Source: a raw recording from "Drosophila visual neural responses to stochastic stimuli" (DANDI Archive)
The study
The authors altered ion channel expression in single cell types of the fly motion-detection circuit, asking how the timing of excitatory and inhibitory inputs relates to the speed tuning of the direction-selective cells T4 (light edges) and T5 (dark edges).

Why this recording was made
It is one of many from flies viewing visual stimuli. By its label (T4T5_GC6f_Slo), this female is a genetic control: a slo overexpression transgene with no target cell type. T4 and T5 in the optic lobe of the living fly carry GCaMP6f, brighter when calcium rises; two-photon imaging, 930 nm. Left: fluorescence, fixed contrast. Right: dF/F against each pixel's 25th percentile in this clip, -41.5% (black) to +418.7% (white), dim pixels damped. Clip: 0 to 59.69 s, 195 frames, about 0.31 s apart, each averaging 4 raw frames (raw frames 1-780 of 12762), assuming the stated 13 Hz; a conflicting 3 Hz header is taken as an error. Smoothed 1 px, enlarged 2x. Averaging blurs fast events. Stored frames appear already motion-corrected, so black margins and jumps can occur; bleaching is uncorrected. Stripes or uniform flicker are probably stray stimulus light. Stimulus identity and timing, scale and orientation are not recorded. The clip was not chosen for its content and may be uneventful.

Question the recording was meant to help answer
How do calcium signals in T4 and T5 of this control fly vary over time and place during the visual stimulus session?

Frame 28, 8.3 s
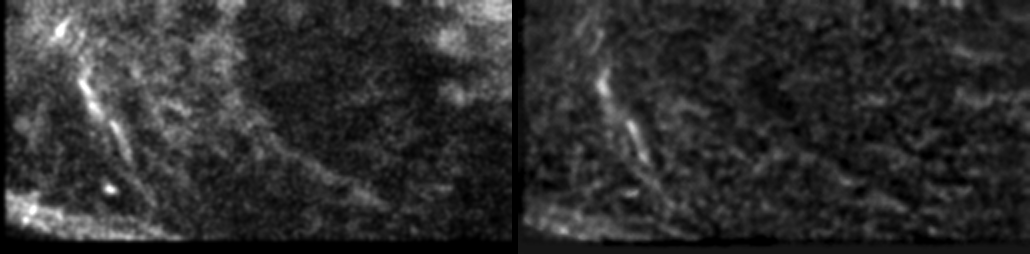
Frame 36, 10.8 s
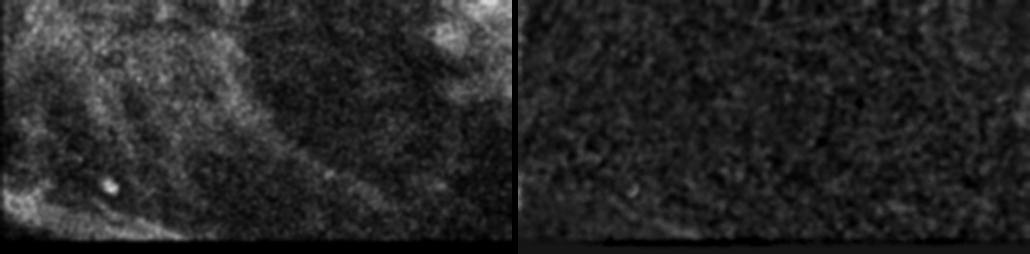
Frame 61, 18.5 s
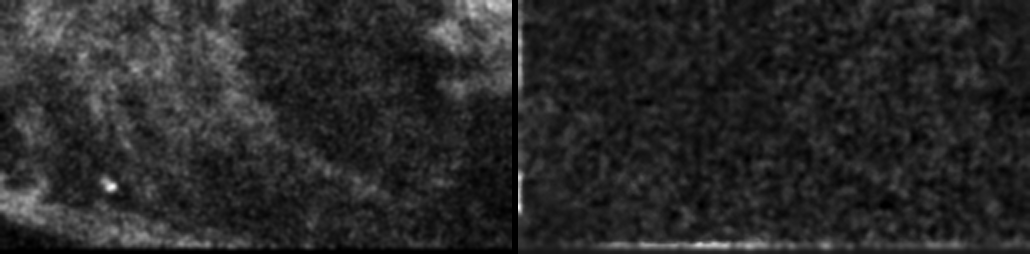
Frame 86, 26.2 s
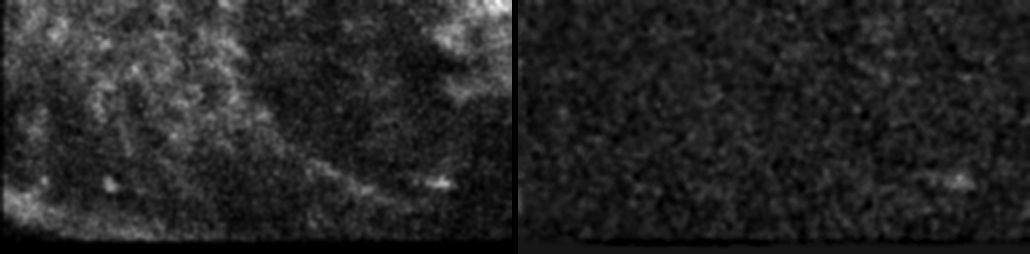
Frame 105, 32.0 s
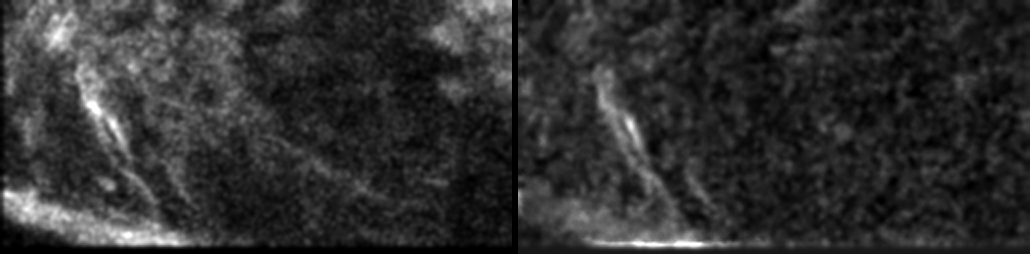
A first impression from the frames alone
Parallel fibres lead the sweep whichever way the sweep runs, at a nearly fixed 24 s phase, so they do not behave as a fixed point on the moving edge's path. Seen: fibres rise at 8.0, 31.7 and 56.0 s (steps of 23.7 and 24.3 s), always before a sweep: by 3.4 s before the one at 11.4 s, by 1.5 s before the reversed one at 33.2 s, and by 3.4 s before the one at 59.4 s. They are silent before the sweeps at 23.4 and 45.5 s. Inference: if one edge moving back and forth drove both fibres and sweep cells, their order should reverse with direction, and it does not. If edges start every 12 s at one speed, the outer tract (active at about 11.4 and, folded by 24 s, about 10.8 s) lies near mid-path, so fibres at phase 8 s in both directions fit the start of a light edge better than a place on its path. They could be wide-field or onset-sensitive ON processes, off-target cells, T4 cells of another subtype, or neurites driven by behaviour. They also hold calcium for 1.5 to 2.5 s, while sweep sites lose half in about 0.3 s.

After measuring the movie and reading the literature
Fly fibres lead sweeps whichever way they run
In a fly watching a repeating display, a bundle of thin nerve fibres lit up at nearly the same point of each 24-second half-cycle (3 of 3 times) although the main wave of activity reversed direction, and a second fly's fibres did the same at the same times, so the display probably drives them.

What cannot be known comes first: there is no stimulus log, the clip holds three fibre events, and the labelled cells cannot be traced. Cause, light polarity and cell identity are therefore untested.

What is seen is solid. T4 and T5 cells report local motion, and a moving patch of activity marks an edge crossing the view. Here that sweep runs one way at about 12 and 24 s, the other way at about 34 and 46 s, and begins the first way again as the clip ends. A bundle of thin fibres lights at 8.0, 31.7 and 56.0 s, in 3 of 3 alternate 12 s periods, and is silent before 2 of 2 others. Shifted windows give nothing comparable in 17 of 17 controls.

A second control fly, 15982747, repeats the timing in 3 of 3 events, the first weakly; a third, 15983264, does so only in parts, with no fibre active in all three. Three Mi4 flies show other planes and are uninformative. Shared timing makes behaviour unlikely.

The first reader inferred that the fibres are not a fixed point on the moving edge's path. That is supported if edges start every 12 s at one speed, which is unrecorded. A sharper test uses order within the bundle. In 15982747 activity crosses the fibres from right to left in 3 of 3 events, taking about 1 s in the two strong ones, while the later sweep reverses. This favours a stimulus component that moves the same way each half-cycle, seen by cells with ordered receptive fields, over a simultaneous response to light onset. The main fly is weaker: 2 of 3 events keep that order, block timing correlates at 0.29 to 0.55, and its neuropil slopes differ in sign within the null. The fibre event also overlaps the reversed sweep at 33.2-34.2 s. I therefore hold the account at about 55%.

The claim that fibres hold calcium needs correction: they stay active for 1.9-2.8 s and then fall quickly.

Processing could not easily make this. Averaging four raw frames limits timing to 0.31 s, so differences below that, including most of the main fly's fibre order, are not secure; it cannot create a 24 s phase shared by flies. One focal plane could hide where the fibres lead, and the 60 s excerpt limits the count and cuts off the last sweep. Clipping touches 0.9% of bundle pixels, and residual shifts are small.

The source paper could not be read. The nearest opened paper, PMC8769539, shows mapped and depth-dependent T4/T5 tuning, which could make this ordinary. What remains as new is a fixed-phase, unreversed fibre response in two flies; the stimulus log would probably decide its meaning.

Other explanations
(a) Response to the start of a light edge or a luminance step, as the first reader suggests (about 20%). For: fixed phase, every second 12 s period. Against: a simultaneous transient would not cross the bundle in order over about 1 s (1 fly). Not excluded, since an entering edge gives both. (b) Wide-field or off-target cells (about 15%). For: sustained response; strip, blob and fibres together. Against: ordered fibre timing in 15982747. No tracing possible. (c) One fixed place on the path of one back-and-forth edge (about 7%). With equal 12 s starts and one speed (both unrecorded), a point reached at 8 s forward should be reached near 14 s in reverse; it comes at 7.7 s. Unequal starts would rescue it, but the unreversed fibre order would then need explaining. (d) Behaviour or image motion (about 3%): same times in separate flies; shifts small.

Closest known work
Nearest opened: PMC8769539 (passages): T4/T5 axon terminals with ON and OFF edges; directional tuning is mapped topographically and subtypes vary with imaging depth. Same: cells in one plane can prefer different motion directions, which could make this result ordinary. Differs: averaged terminal tuning, no fibre timing against a reversing sweep. PMC5047565 (passages): terminals form a topographic map in four layers; no fibres. PMC8371135 (passages): ON/OFF receptive fields and sustained or transient flash responses of T5 inputs; other cells. PMC5582866 (abstract only): four subtypes, cardinal directions. Left as new: only the fixed phase and unreversed order of these fibres, within a short clip.

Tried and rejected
Slow calcium decay as cause of long events: rejected. Saturation: 0.9% of pixels. Reversal of order within the bundle: not found in 15982747; small and inconsistent in the main fly. Neuropil centroid slopes as proof of same-direction motion: inside the null in the main fly and mixed in 15983264, so not used as proof. Strict alternation of horizontal and vertical epochs: poor fit because fibres and reversed sweep overlap. Not runnable: alignment to stimulus log, later raw frames, T4-only or T5-only labelling, tracing.

